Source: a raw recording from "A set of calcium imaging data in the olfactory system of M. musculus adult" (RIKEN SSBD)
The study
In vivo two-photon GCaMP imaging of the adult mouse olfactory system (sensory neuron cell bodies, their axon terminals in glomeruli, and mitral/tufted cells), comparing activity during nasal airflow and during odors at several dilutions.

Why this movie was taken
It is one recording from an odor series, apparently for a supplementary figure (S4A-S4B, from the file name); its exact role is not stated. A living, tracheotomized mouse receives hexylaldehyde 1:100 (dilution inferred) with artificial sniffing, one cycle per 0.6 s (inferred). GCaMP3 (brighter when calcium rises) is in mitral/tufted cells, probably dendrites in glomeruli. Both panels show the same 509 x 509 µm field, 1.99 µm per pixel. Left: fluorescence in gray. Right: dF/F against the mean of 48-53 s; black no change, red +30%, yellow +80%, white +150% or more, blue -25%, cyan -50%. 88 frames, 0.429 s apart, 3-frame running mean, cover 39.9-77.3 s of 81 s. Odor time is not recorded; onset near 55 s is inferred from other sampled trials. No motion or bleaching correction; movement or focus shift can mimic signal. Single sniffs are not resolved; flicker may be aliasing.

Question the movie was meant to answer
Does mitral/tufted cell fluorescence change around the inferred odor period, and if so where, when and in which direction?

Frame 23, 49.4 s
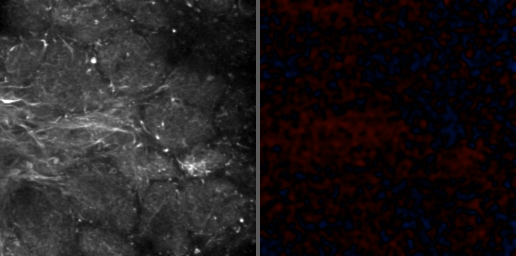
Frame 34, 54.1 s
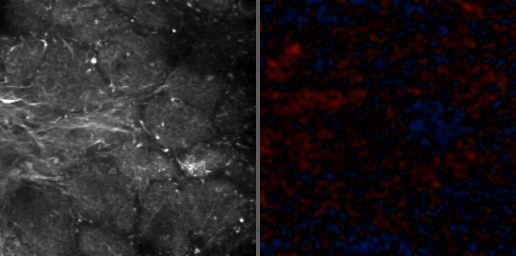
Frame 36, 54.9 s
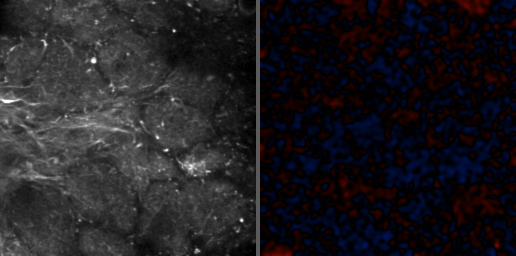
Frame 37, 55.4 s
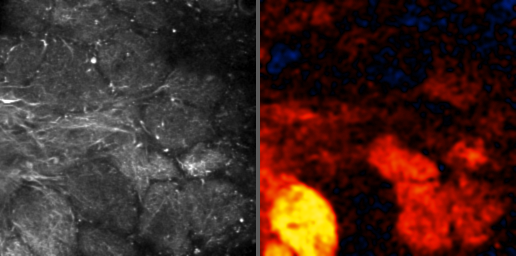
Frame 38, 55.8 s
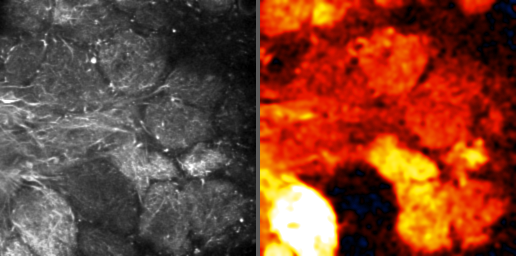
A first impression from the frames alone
Territories that follow the sniffs before odor are largely the ones later suppressed. Seen: my pre-odor notes place the 1.5 s rhythm mainly in the strands and the bright tuft, more weakly right of the strands and at far lower right, and almost nowhere in the upper territories. After 58 s, below-reference signal appears in the strands, the star-shaped core of the bright tuft, the glomerulus right of the strands and the far lower-right corner. The upper territories stay raised or near rest. Inference: the odor mainly removes ongoing airflow-driven activity, so pre-odor sniff coupling may predict the sign of the late response. Only tonically active tufts have calcium to lose, so visibility of suppression could explain part of the match. The lower-left corner and bottom-edge patches are not known to have the rhythm and may be exceptions.

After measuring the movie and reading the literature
Regions that later dim had pulsed with airflow
In one mouse olfactory bulb field, 7 of 11 marked regions that pulsed with each artificial sniff of plain air dimmed below their starting level late in or after the odor, against none of 12 weakly pulsing regions, and the pulsing of all seven weakened while they were dim; whether the odor removed their airflow drive is untested.

The key tests, airflow off and a blank trial, could not be run, and some counts go against a general rule: 4 of 11 airflow-coupled regions never dim, and at 60-65 s only 1 of 11 has.

A tracheotomized mouse had air drawn through its nose every 0.6 s. The scan is too slow to see this, but the rhythm survives as a 1.5 s beat. It is sniffing: it folds to 1.67 Hz in both trials, and its phase slides down the image as line scanning predicts. The corrected amplitude map repeats at rho 0.90. Strands and tuft core swing by 15-18% of rest, several lower regions and the glomerulus right of the strands by 5-12%, upper regions by 0-6%. Some glomeruli pulse nearly half a cycle out of step.

The pairing holds in part. Of 23 hand-drawn regions, 6 of 11 rhythmic and 0 of 12 others are below rest at 75-77 s; counting 67-70 s too, 7 of 11 and 0 of 12. About 80% of dimmed pixels lie in the top rhythm quartile. The link survives crossing trials and removing brightness, with partial rho about -0.36 at 67-70 s and -0.44 at 75-77 s. The lower-left corner and edge fit; the lower-right margin does not dim.

In all seven regions that dim, in both trials, rhythm is weaker at or near the dim period. Strands and tuft core fall from 15-18% to 1-3% at 70-77 s, while neighbors still pulse. The right glomerulus falls from 9% to 2-5% during its dip and regains rhythm as its mean recovers; my earlier statement that it kept pulsing while dim is withdrawn. This agrees with loss of ongoing airflow-driven activity, but mechanism is untested. A supralinear indicator with falling tonic calcium could give much of it, although strand rhythm was more than halved while the mean was near rest. Most deep dimming follows the inferred odor end near 67 s, so adaptation is open.

Brightness contributes: rhythmic pixels end negative in 92% of the brightest quartile and 14-37% elsewhere, while bright, weakly rhythmic pixels do so in 18%. The running mean could hide rhythm only if the sniff rate changed for the whole field, which neighbors contradict.

The repeat is the same field and odor. The likely source, Iwata et al. 2017, was not readable. The nearest opened paper, PMC6597857, reports that detecting suppression depends on baseline activity and that clean air suppresses some cells. A map of pre-odor sniff amplitude against later dimming was not found. This is a new case of a known kind.

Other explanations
1. Tonic calcium loss with a supralinear indicator, airflow drive unchanged. For: GCaMP-type response flattens at low calcium; rhythm and mean fall together in the right glomerulus. A square-law sketch fits the strands, tuft core and left edge if about 72-78% of resting F (of display intensity) is calcium-independent. Against: strand rhythm fell by over half while the mean was near rest. Not excluded; 30%.
2. Visibility floor. For: rhythmic pixels in the brightest quartile end negative in 92%, elsewhere 14-37%. Against: bright, weakly rhythmic pixels in 18% only; partial correlation survives. Contributes; 45% as a substantial part.
3. Odor excitation hides suppression. For: exceptions stay raised by odor. Against: controlling the early rise slightly strengthens the link. Partial; 40%.
4. Adaptation after odor. For: loss outlasts and deepens after the odor. Against: strands rose only about 45% before sinking, while the +300% lower-left glomerulus gains rhythm (16-19% at 70-77 s). Receptor-specific form possible; 30%.
5. Raw-data processing. Running mean: a sniff-rate change toward its null near 0.78 Hz could erase rhythm, but would do so everywhere; neighbors keep it and an injected 10% rhythm is recovered in every window (the fit is linear, so this checks filtering only). Gamma, unknown offset and excerpting can alter percentages, not opposite signs in abutting regions. Fast transients make 63-71 s estimates unstable in the lower-right glomerulus (1.5-18%); the right glomerulus is stable across detrending orders. Focus, drift, bleaching: shift <=0.16 px, flat pre-odor mean. 4%.
6. Too few independent regions: one strand system supplies most suppressed pixels. Chance match about 12%.
7. Fluorescence spill can spread weak in-phase rhythm, but not antiphase rhythm.

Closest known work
Passages read only.
NEAREST: PMC6597857 (opened, Short and Wachowiak 2019): detecting suppression with GCaMP6f depends on baseline activity; cites suppression of ongoing activity in about a third of M/T cells; shows cells suppressed by clean-air inhalation. Left as new: a field map of pre-odor sniff amplitude compared with later dimming, and rhythm weakening in the regions that dim. Differs in single inhalations at 0.25 Hz and cell-level analysis.
PMC8059884 (opened, 2021): suppressive M/T calcium nearly always comes with reduced glutamate input; no pre-odor rhythm predictor seen.
PMC13116878 (opened, 2026): stable glomerular basal map partly driven by airflow, said to permit graded decreases to odor; tonic ratios, not sniff amplitude.
PMC7378796 (opened, 2020): baseline sniff coupling used to classify mitral and tufted cells, whose odor responses differ.
PMC3027679 (opened, 2011): airflow sets spontaneous M/T patterns, including suppressive ones; cells whose odor response changed with flow were not systematically those whose spontaneous activity changed.
PMC6367436 (opened, 2019): lateral inhibition differs with respiratory phase; baseline firing did not correlate with percentage of inhibitory spots.
PMC11908152 (opened, 2025): suppressed M/T glomeruli; no rhythm predictor seen.
PMC4585128 (opened, 2015): habituation after 30 s odor from reduced peripheral input; supports rival 4.
PMC3610170 (opened, 2013): sniff-driven M/T glomerular dynamics.

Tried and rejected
Withdrawn: my first draft said the right glomerulus dimmed without losing rhythm, implying two kinds of suppression. A window placed on its dip shows rhythm at 5/1.5% (9% before), recovering with the mean. Also rejected: scan noise as the flicker; drift and duplicate frames; brightness as the whole explanation; phase-signed rhythm as a better predictor than amplitude (partial rho -0.12 to +0.15); airflow stopping after odor; global rhythm loss in odor (excited regions rise to 20-46%), which also shows the method detects gains. Not significant: the pairing at 60-65 s by region count (p 0.48) and at 67-70 s with the 7% cut (p 0.056).

